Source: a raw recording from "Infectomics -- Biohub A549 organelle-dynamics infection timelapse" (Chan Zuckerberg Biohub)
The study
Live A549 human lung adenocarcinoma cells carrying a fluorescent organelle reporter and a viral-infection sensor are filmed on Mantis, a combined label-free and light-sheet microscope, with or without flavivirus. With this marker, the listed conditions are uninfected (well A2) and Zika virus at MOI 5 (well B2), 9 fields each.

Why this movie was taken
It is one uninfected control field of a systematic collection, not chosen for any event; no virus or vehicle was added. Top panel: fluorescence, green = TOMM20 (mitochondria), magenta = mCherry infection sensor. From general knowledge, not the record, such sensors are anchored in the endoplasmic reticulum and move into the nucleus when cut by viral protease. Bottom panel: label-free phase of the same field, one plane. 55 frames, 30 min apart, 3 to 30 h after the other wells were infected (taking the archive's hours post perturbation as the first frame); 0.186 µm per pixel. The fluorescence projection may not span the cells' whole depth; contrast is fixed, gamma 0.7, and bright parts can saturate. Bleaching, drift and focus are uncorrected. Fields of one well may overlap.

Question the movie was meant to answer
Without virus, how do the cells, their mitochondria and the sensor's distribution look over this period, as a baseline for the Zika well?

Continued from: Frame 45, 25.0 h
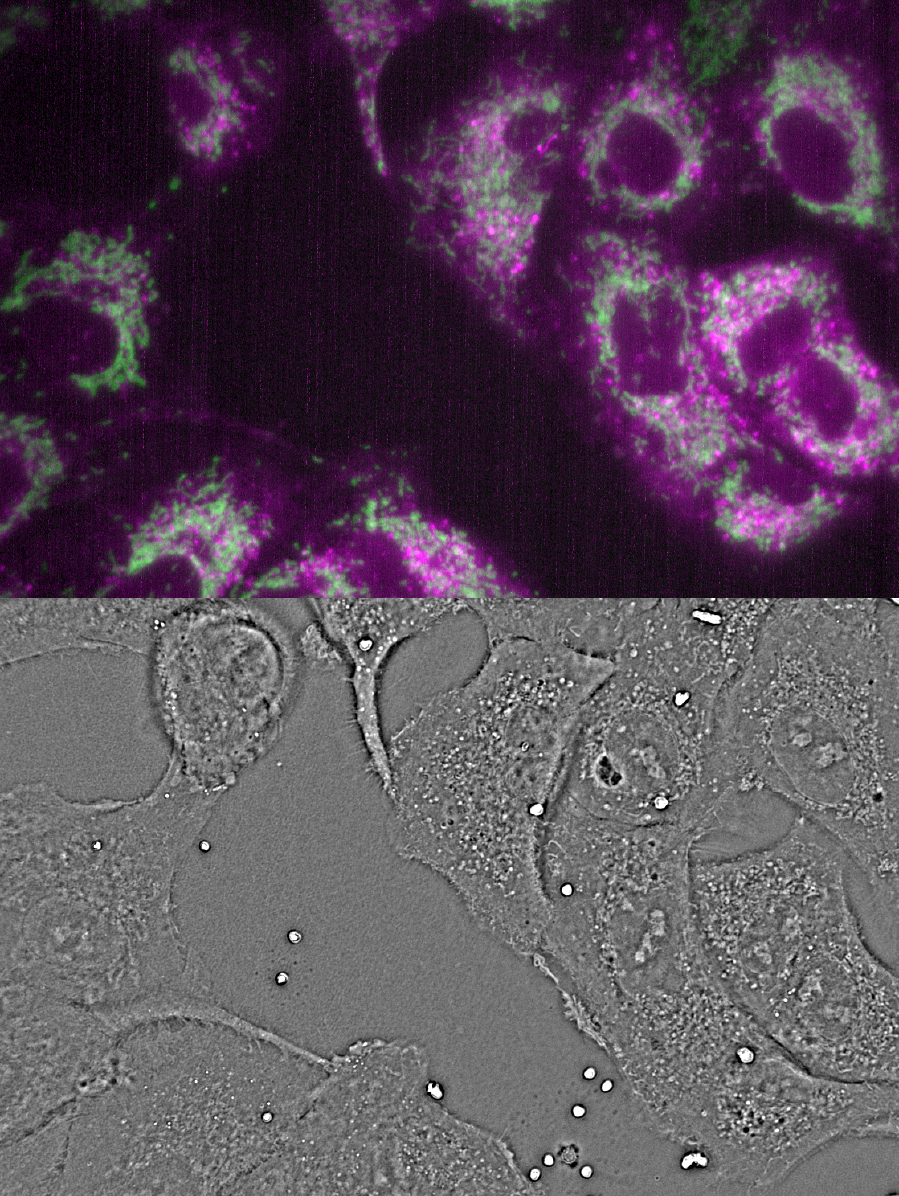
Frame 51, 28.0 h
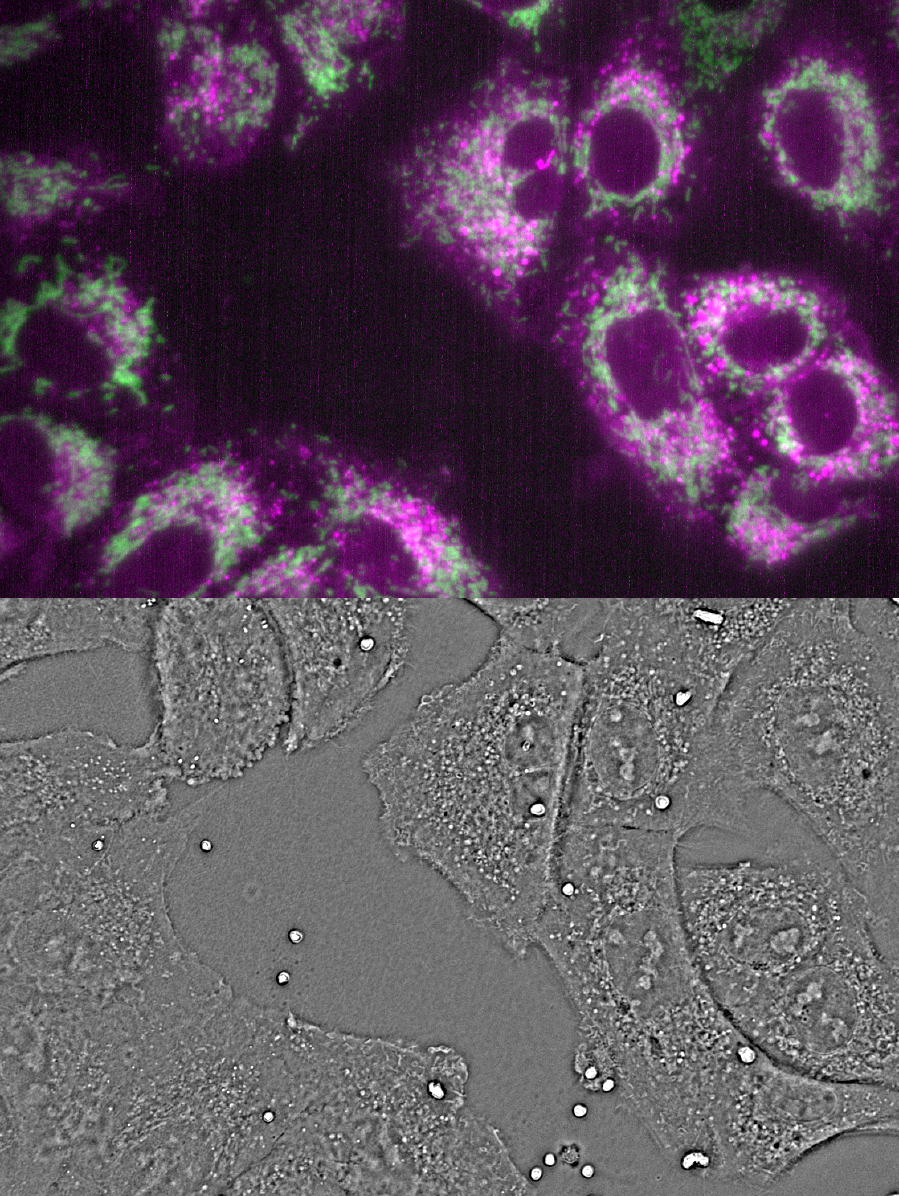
The older pair still does not spread, about a day after its division. Its brief smoothing is over: blebs line its free edge again from 26.0 h. Its dome looks flatter and more granular by 28.0 h, and TOMM20 and sensor puncta fill it more evenly, but it stays about 25 µm wide, without a lamella. Contractile cortex and weak adhesion may both persist. Two mitochondrial rings are clear again at 26.0–27.0 h, probably around two nuclei; whether it is one cell or two remains unclear.

The process reaching toward the front cell pulls back by 25.5 h, so any contact was brief. Its cell then re-extends as a broad lamella and settles beside the pair.

In the opposite group, an edge cell withdraws its long process, is round at 26.0 h and respreads from 26.5 h, its mitochondria forming a cap beside a nucleus. This is probably another division, with any sister beyond the edge. Its diffuse nuclear mCherry resembles the earlier post-mitotic haze.

Mitochondria clear from over the front cell's lower nucleus and its rear neighbour's, supporting overlay rather than nuclear entry. The paired nuclei now each have fuller mitochondrial rings, so their caps have relaxed.

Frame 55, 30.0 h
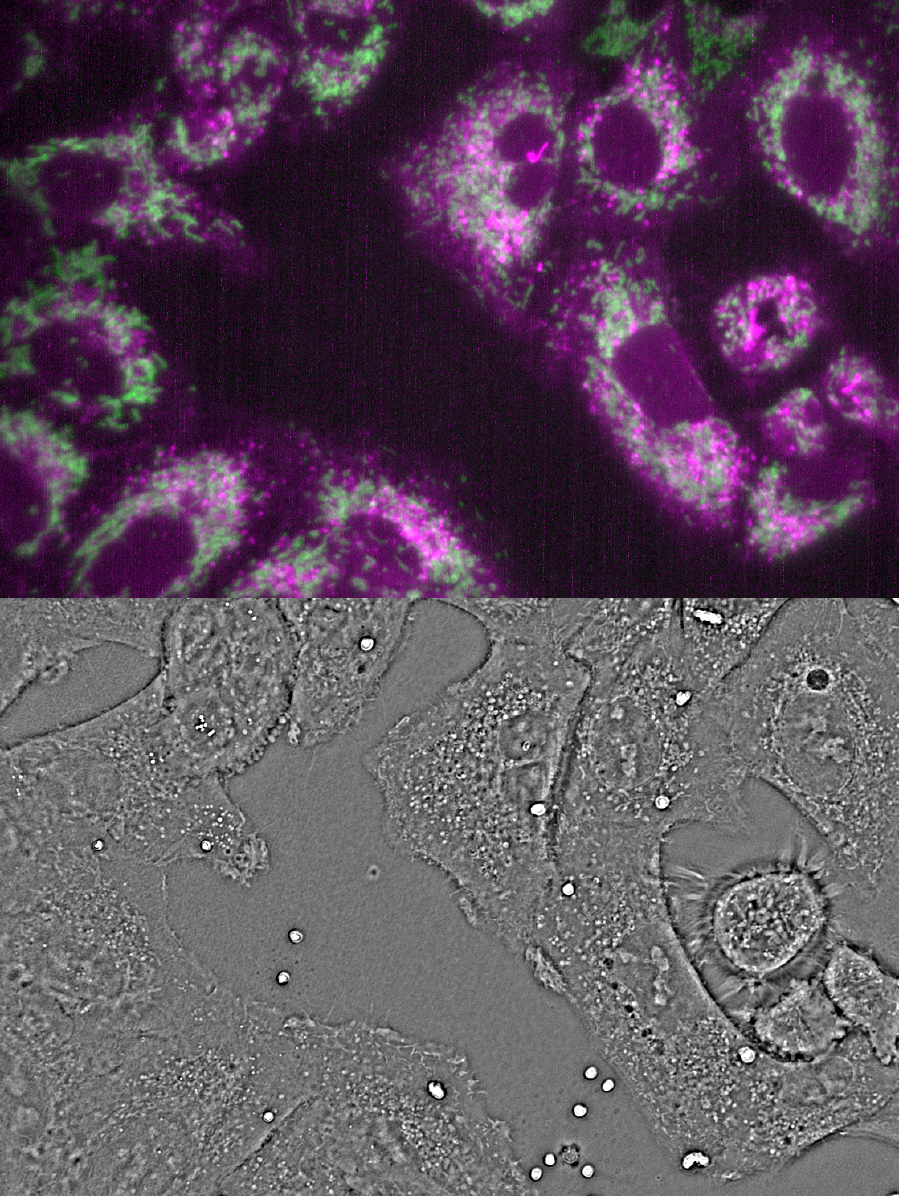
The paired cells divide again, which settles whether they were one binucleate cell: they were two. The lower cell alone rounds up by 29.5 h, with mitochondria excluded from a dark centre, and is two small cells by 30.0 h. The upper one then rounds up on retraction fibres with a similar clear centre, probably in mitosis. Both were born around 7.5 h, so the lower one's cycle took about 22 h, and the sisters stayed closely timed. Before rounding, both gather sensor against one side of the nucleus, most strongly in the upper cell, as their mother did at 6.5 h. Organelle gathering before mitosis may explain this, but the cell that divided near the lower edge at 22.0–22.5 h carries a similar cluster now without rounding, so it is not specific. The gapward neighbour's nucleus now has a straight edge facing the vacated space.

In the opposite group, the older pair draws in at 28.5 h with deep creases, then flattens again, still blebbed along its free edge. Another cell extends a ruffled, mitochondria-carrying protrusion into the gap.

The recording ends with no cleavage-like nuclear filling, though sensor puncta, overlays and faint nuclear haze persist. The uninfected baseline therefore includes repeated rounding and reshaped mitochondria.

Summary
A549 cells here crawl, contract and divide while microtubules probably position their TOMM20-labelled mitochondria and vesicles around the nucleus. Two groups border a gap and cover about half of the field's open ground by 30.0 h, but not by a steady advance. The front cell's edge gains about 12 µm by 7.5 h, wavers, gives back 7–8 µm between 11 and 14 h and recovers most of that after 23 h; a process from the opposite group reaches about 22 µm within an hour and retracts (23–25.5 h). Nuclei and mitochondrial rings narrow and round up again as neighbours move, probably through crowding and tension.

Divisions are seen at 3.5, 7.5, 19.0 and 30.0 h, with others very probable at the field edge (3.5–4.0, 10.5 and 22.5 h) and possible at 26.0 h. Where the rounded cell is well resolved, mitochondria and sensor puncta leave a clear centre, and both daughters inherit them. After the 7.5, 19.0 and 22.5 h divisions, the organelles cap one side of the new nucleus; the 7.5 h caps take many hours to spread into rings. The 7.5 h daughters flatten within an hour and stay pressed together; the lower divides at 30.0 h as the upper rounds up. The 3.5 h pair forms mitochondrial rings instead, blebs from about 9–10 h, and flattens only slightly by 28–30 h without extending a lamella.

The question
The movie answers this clearly for appearance but only partly as a measured baseline. Uninfected cells stay attached and dividing, with no clear death in view. Mitochondria remain short threads and networks, forming rings, caps or crescents with shape and cycle stage (6.5, 11.0, 20.0 h). The sensor stays mainly as cytoplasmic haze and puncta, with rims and folds around nuclei after mitosis (7.5–20 h) and weak nuclear haze. No nucleus shows the strong, lasting filling expected from cleavage; a Zika field of the same dataset shows bright filling of several nuclei by about 17.5 h and more later, so the readout can detect it. Rounding, blebbing, vacuoles (5.0, 23–26 h) and modest post-mitotic haze (15–20% above neighbours, 20.5–23.0 h) are therefore not evidence of infection alone. One cell at the field edge carries almost no sensor and would look uncut even if infected. Both markers' mean signals fall until about 18–20 h and rise late in all four control fields examined, partly as cells cover more ground, so intensity trends and fixed thresholds cannot be trusted without correction.

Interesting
1. The front cell keeps two adjoining nuclear profiles and does not divide, and becomes more granular in phase by 20–30 h. It may be binucleate and arrested after failed cytokinesis. Confidence is moderate for two nuclei and low for arrest, because the ring cell behind it, and a cell born at about 4 h, also go undivided to the end. DNA and lamin staining, p21 or senescence markers and longer tracking would test this.

2. The 3.5 h daughters fail to spread normally for more than a day, yet keep their mitochondria. Blebbing eases briefly at 25.0 h and returns by 26.0 h. Poor adhesion or incomplete abscission could leave the cortex contractile. The delay is certain; the cause is not. Membrane and midbody labels, integrin staining, fibronectin coating and low-dose ROCK inhibition could separate these.

3. Sensor gathers beside or around the nucleus before mitosis in the ring-mitochondria mother (6.5 h), in a cell near the lower edge (21.0–21.5 h) and in both daughters of the first (28.5–29.5 h). This may be Golgi-associated or lysosomal vesicles collecting near centrosomes, a possible false positive for cleavage scoring. It is not specific to mitosis: the lower-edge cell carries a similar cluster from 27 to 30 h without rounding. Confidence is moderate in the pattern and low in identity and timing. Co-imaging LAMP1, Golgi and centrosome markers, with and without a non-cleavable sensor, would test it.

